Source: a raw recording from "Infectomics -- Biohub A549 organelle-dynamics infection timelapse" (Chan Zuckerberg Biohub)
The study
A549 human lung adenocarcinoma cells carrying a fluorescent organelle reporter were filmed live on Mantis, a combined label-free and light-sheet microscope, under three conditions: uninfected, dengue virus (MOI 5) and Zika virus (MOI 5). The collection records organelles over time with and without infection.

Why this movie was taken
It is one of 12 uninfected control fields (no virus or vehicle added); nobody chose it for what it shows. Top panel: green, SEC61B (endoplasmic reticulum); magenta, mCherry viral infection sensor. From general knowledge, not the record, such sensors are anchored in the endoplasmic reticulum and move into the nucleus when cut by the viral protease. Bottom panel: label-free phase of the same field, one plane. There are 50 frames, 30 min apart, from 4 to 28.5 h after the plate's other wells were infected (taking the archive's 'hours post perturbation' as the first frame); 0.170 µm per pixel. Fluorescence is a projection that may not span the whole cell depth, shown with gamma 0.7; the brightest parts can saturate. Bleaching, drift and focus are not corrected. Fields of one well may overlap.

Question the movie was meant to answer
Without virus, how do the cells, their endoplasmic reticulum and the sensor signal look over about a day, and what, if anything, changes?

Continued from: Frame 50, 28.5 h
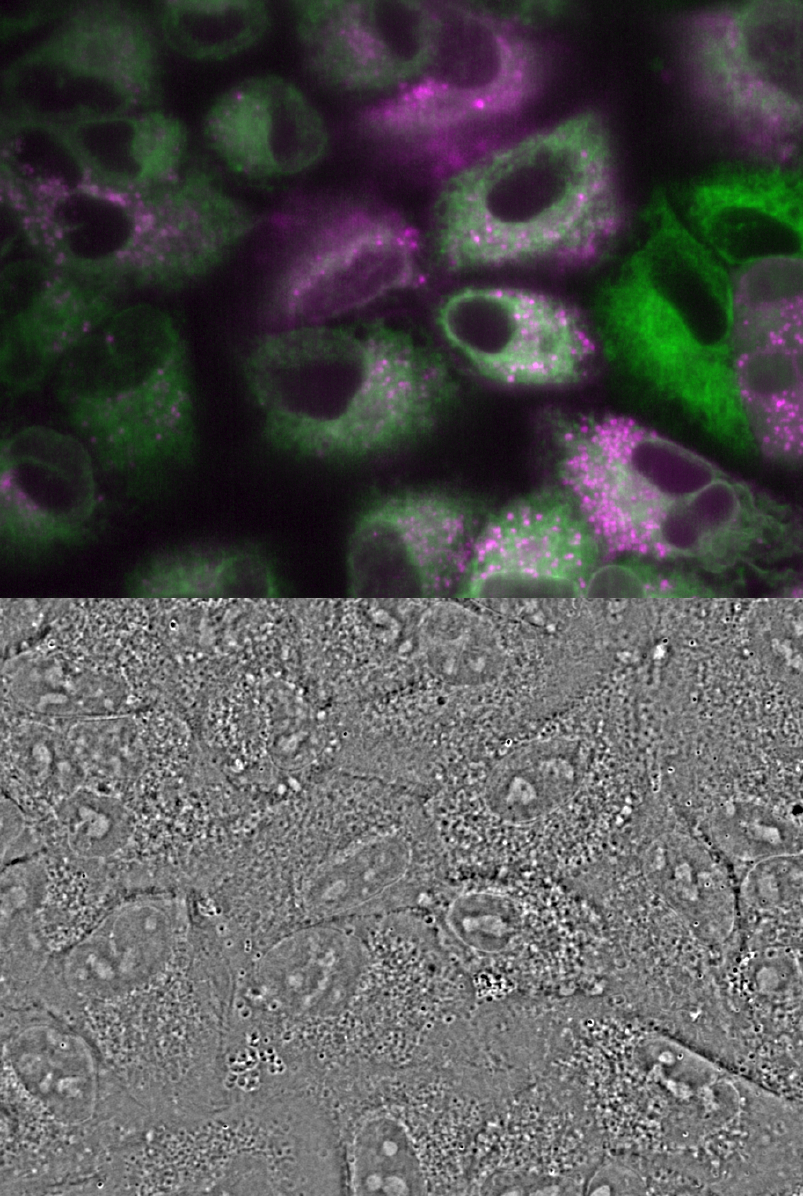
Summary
A549 cells form a spreading, proliferating epithelial sheet whose ER is continually reshaped by division and movement. At 4 h the sheet bordered a gap extending beyond the field. SEC61B outlined nuclei and filled the cytoplasm, while sensor lay mainly in puncta, probably lysosomal.

About eleven divisions were visible, some partly at the field edge, plus one probable (6.0–7.0 h), from 4.5 to 28 h, with a cluster at 15–17.5 h. Rounding to two daughters usually took an hour or less. ER surrounded a dark central zone, passed to both daughters and rimmed new nuclei within about half an hour of furrowing, after which daughters flattened.

Rounding near the gap temporarily undid spreading. The gap narrowed from about 32 to 23 µm by 11.5 h, then slowly to about 18 µm by 22 h; after that it shortened quickly and closed within the field by 28.5 h, with thin, ER-poor lamellae probably leading. One cell blebbed at 23.5 h, but its fate is unknown. Field-wide changes in ER sharpness and brightness mostly followed focus; other fields and wells dim at the same times.

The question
The movie answers partly. Without virus, the cells stay largely attached and divide. Their ER keeps nuclear rims and spread cytoplasmic membrane, apart from brief mitotic rearrangements (4.5–5.0, 19.0–19.5, 27.5–28.0 h). Sensor remains mainly punctate and most interphase nuclei exclude it (4.0, 18.0, 28.5 h). Haze over some nuclei and mixing in mitosis (11.5 h) occur without viral protease, but nothing resembles the brightly filled nuclei of a dengue-infected field of the same plate by 11 h. A related ER-anchored reporter likewise stayed out of nuclei in mock-infected cells (PMC9640912). The clearest lasting change is that the sheet fills its gap.

Focus shifts (7.0, 16.5–17.0, 20.0–22.5 h) and possible bleaching prevent conclusions about slow changes in ER amount or sensor level. One unselected field cannot give a population baseline.

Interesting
1. Mitosis brings sensor into the former nuclear area. In probable anaphase at 11.5 h, membrane and sensor lay between two chromosome sets. Diffuse haze was already in the mother's nucleus before division, about twice a neighbour's, and was similar in both daughters at 14.5 h, so it was not clearly caused by mitosis; some uncut soluble sensor or out-of-focus membrane could explain it. Confidence: high for mixing, low for the haze's cause. Test: add a chromatin marker, take optical sections, and compare a cleavage-resistant sensor.

2. Closure slowed mid-movie and quickened after 22 h. The slow phase includes the division cluster, when rounding withdrew margins; later crowding may push or free cells to spread. Shrinking gap geometry, unseen neighbours or the part of the gap out of view could explain it equally well. Confidence: low. Test: block division before the cluster, separately inhibit Arp2/3, and track fronts across many whole gaps.

3. The granular cell survived a strikingly beaded margin. Prominent at 18.0 h and again at 26.0–28.0 h, the beads were less conspicuous but still present at 28.5 h while its ER and nucleus stayed intact, suggesting blebbing or attached vesicles rather than death. Its early second profile, with nucleoli, was probably a nuclear lobe or second nucleus; the later small, focus-dependent one was probably a vacuole. Confidence: moderate for survival, low for cause. Test: membrane, lysosome and DNA dyes, a caspase reporter, and myosin inhibition.

